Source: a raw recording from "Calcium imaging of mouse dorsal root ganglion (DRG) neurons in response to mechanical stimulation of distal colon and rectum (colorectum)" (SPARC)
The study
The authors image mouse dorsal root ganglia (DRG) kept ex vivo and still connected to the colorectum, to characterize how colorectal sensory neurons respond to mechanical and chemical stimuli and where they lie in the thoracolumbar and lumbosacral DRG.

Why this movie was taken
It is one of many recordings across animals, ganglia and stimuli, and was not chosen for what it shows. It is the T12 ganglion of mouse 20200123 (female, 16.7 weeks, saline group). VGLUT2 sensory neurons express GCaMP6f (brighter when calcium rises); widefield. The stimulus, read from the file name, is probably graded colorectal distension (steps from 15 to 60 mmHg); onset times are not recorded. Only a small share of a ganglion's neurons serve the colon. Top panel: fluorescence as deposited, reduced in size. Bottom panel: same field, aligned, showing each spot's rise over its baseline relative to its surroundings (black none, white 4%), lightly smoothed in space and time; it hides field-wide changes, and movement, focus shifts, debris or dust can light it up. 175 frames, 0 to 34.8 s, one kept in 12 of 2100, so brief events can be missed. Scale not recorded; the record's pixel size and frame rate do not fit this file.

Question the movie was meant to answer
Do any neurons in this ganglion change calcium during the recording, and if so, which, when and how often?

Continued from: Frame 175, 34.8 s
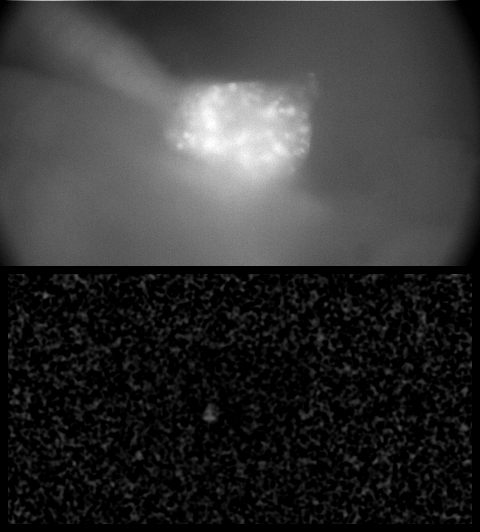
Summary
The T12 ganglion houses sensory neuron cell bodies, a few of which probably serve the colorectum. When stretch opens mechanosensitive channels in colonic endings, spikes travel along the axon. Those that invade the soma open voltage-gated calcium channels, and GCaMP6f brightens. Pumps and mitochondria then clear the calcium.

From 0 to about 32 s, the neurons keep their resting pattern of glow, which fades by about 1%, probably by bleaching, and no soma gives a convincing rise. Yet the colon was probably distended. The ganglion makes four tiny held shifts, near 5 to 9.6, 11.4 to 16, 17.6 to 22.8 and 24.2 to 29.2 s. They match a published protocol of four 5 s pressure steps (PMC6513768), occur with nearly the same timing in a second distension recording of this ganglion, and are absent in its fluid-flow recording. Faint patches at the margin around 4.8 to 5.8 s, 9.8 to 10.8 s and 15.4 s lie on the edge that these shifts move and never take a cell's shape, so I do not count them as firing.

At about 33.0 s, perhaps a few tenths of a second earlier, one probable neuron among the blurred somata toward the cord-joined end begins to raise its calcium. Its signal builds to 33.6 s and stays up at about 1% until the recording ends at 34.8 s, which suggests repeated spiking. The other visible neurons stay quiet.

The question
The movie answers this partly. One neuron probably changes its calcium, once, from about 33.0 s to the end. The frames from 33.0 to 33.6 s show the onset, and those to 34.8 s show the same compact spot held above baseline; the frames at 0.0, 4.8, 16.2 and 25.2 s show no such spot. The rise is too small to see by eye in the fluorescence but is present there when measured, and neither movement nor defocus accompanies it. No visible soma follows any of the four probable steps; a sustained rise of half a percent should have been detectable. Deep cells, spikes in blurred cells, brief events between kept frames and steady firing could all be missed. The cause cannot be assigned, because the pressure was not recorded, the step times are inferred and colonic identity is unknown.

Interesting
1. The ganglion is probably nudged by four distension steps, yet no visible T12 neuron answers them. Confidence that the shifts mark the steps is fairly high; that no well-resolved soma was strongly driven, high. Thresholds above the pressures used, mechanically insensitive afferents, lost conduction or simply no colonic soma in view could explain it. Logged pressure, retrograde tracing from the colon and electrical stimulation of the nerve would separate these.

2. The neuron responds alone, three to four seconds after the last probable step. This argues against a simple high-threshold stretch response. Other recordings of this ganglion each show one different site whose signal changes slowly without obvious relation to the stimulus, so spontaneous activity is a reasonable guess; an afferent excited by the colon's own contraction is another. Confidence in a real calcium rise is fairly high; in its cause, low. Repeated distension and recordings without a stimulus would test this.

3. The neuron holds its calcium up for over a second without decay. This could mean sustained firing or slow clearance after a strong burst. Its spot is about twice as wide as the sharpest somata, so it may be a blurred cell or two abutting ones. Confidence in sustained firing is low to moderate. The full 2100 frames would refine the onset, and longer imaging with a sharper focal plane or simultaneous axon recording would settle the rest.

